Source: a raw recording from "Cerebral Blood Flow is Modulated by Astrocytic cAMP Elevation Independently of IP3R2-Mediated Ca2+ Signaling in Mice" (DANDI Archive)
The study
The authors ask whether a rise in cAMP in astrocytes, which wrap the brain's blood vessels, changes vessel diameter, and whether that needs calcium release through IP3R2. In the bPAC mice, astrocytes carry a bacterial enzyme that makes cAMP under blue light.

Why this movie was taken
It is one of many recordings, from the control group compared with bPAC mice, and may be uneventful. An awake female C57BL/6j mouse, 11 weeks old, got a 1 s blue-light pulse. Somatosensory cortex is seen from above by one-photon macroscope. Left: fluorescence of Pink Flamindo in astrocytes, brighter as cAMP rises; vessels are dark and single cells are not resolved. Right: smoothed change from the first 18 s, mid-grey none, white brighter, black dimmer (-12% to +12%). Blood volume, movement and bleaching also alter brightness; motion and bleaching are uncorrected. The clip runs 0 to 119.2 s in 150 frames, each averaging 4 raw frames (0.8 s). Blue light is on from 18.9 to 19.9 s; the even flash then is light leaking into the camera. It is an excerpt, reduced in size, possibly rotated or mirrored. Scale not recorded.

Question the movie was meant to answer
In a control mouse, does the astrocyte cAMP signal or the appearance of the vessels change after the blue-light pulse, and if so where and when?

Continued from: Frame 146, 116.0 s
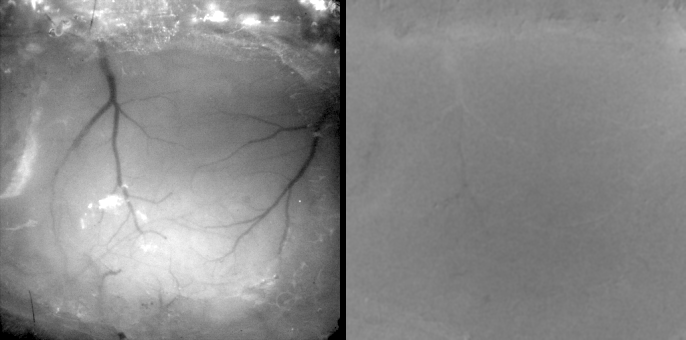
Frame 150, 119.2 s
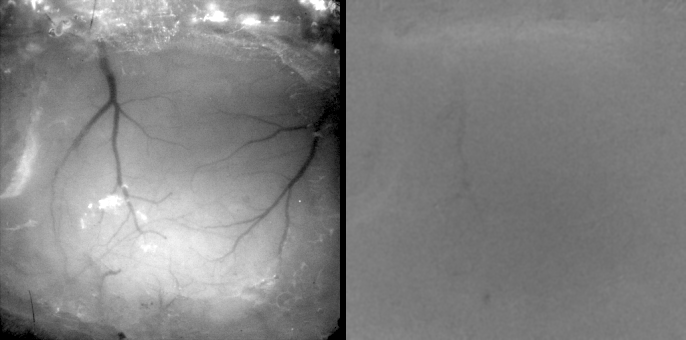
The cortex ends the recording still flickering, with astrocytes showing no cAMP rise almost 100 s after the pulse. Pink Flamindo in the tissue stays near baseline from 116.8 to 118.4 s, then falls broadly within one frame to roughly 1% below it. Astrocytes would be unlikely to clear cAMP that fast across the field.

The pial trees disagree again at 117.6 s: the middle branch of one is dark while the other is faintly bright. Both traces weaken by 118.4 s, and only the dark branch clearly remains at 119.2 s. The darker tree has widened from 2 to 3% below baseline around 110 s to 1 to 2% above it, while the other stays at or below baseline. This is the tree that dilated around 86 s, after an earlier movement, so a second dilation may be starting. The brain is still shifting by over a tenth of a pixel, so tilt or defocus cannot be excluded for a change this small.

The tissue between the trees is dim as well as the brightly lit lower half, so bleaching or illumination drift may add to the flicker. Overall, this control shows no light-locked cAMP or vascular response, although small ones could be hidden.

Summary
Astrocytes wrap cortical vessels with their endfeet. In bPAC mice, blue light should make these cells produce cAMP; this control tests what light does without that enzyme. Pink Flamindo reports astrocyte cAMP, but haemoglobin, movement and bleaching also change its brightness. Before the pulse, tissue and both pial vessel trees already swung by about 1%, with a 1.5% brightening at 5.6 s. Leaked light swamped the signal at 19.2 s, and its tail at 20.0 s was gone by 20.8 s. The tissue then flickered about 0.6% below baseline to 36.0 s, and kept swinging by about 1 to 3% later, with a peak at 80.0 s and its deepest dip near 104.8 s. The swings were too fast and too even for astrocytes making and clearing cAMP. Blood volume in the awake brain is the more likely cause of most; measurable brain movement came mainly at 4.8 s, 74 to 80 s and after 109 s. After the second of these, one vessel tree dilated by about 4 to 5%, peaking at 86 to 87 s, while the other did not. The tissue ended slightly dim, with some bleaching likely.

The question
Mostly answered for this trial. Astrocytes show no cAMP rise tied to the pulse: the brightness at 19.2 s and its residue at 20.0 s are explained by leaked light, and nothing builds up to 36.0 s. A bPAC mouse recorded in the same way is still about 15% above baseline at 20.8 s and takes over a minute to recover. Vessel widths averaged from 21.6 to about 39 s stay within 1% of their pre-pulse values, and the dark traces at 20.8 s resemble those before the light. The appearance of one vessel tree does change later, from about 81 to 97 s, but this begins a minute after the pulse and follows a brain movement, so it is probably spontaneous. The movie argues against a large or sustained light response. It cannot exclude a small cAMP change, a diameter change of a percent or two or anything during the flash, and one trial cannot speak for the group.

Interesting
1. One pial tree dilates and darkens from about 81 to 97 s while the other keeps its width. It becomes wider and more absorbing at once, which blur would not do, and the same tree alone widens in another recording of this mouse. It is probably arterial and the other venous; moderate confidence. Identify them by flow direction or an arterial dye, and measure diameters with two-photon line scans.

2. The vessels stand out at 75.2 s before the tissue brightens at 76.0 to 76.8 s, and the dilation follows about 10 s later. A brief loss of blood, perhaps with slight constriction during movement or arousal, could precede relaxation of the artery. A similar order may begin after the movement near 110 s; low confidence, because movement also blurs the view. Motion-correct the movie, image haemoglobin reflectance, and track pupil, whisking and running.

3. The tissue flickers by about 1% over a few seconds throughout, but by only about 0.1% in this mouse under ketamine-xylazine. The flicker therefore depends on the awake state rather than on heartbeat, breathing alone or the lamp; moderate confidence, from one recording of each kind. Compare more recordings with behaviour and respiration measured.

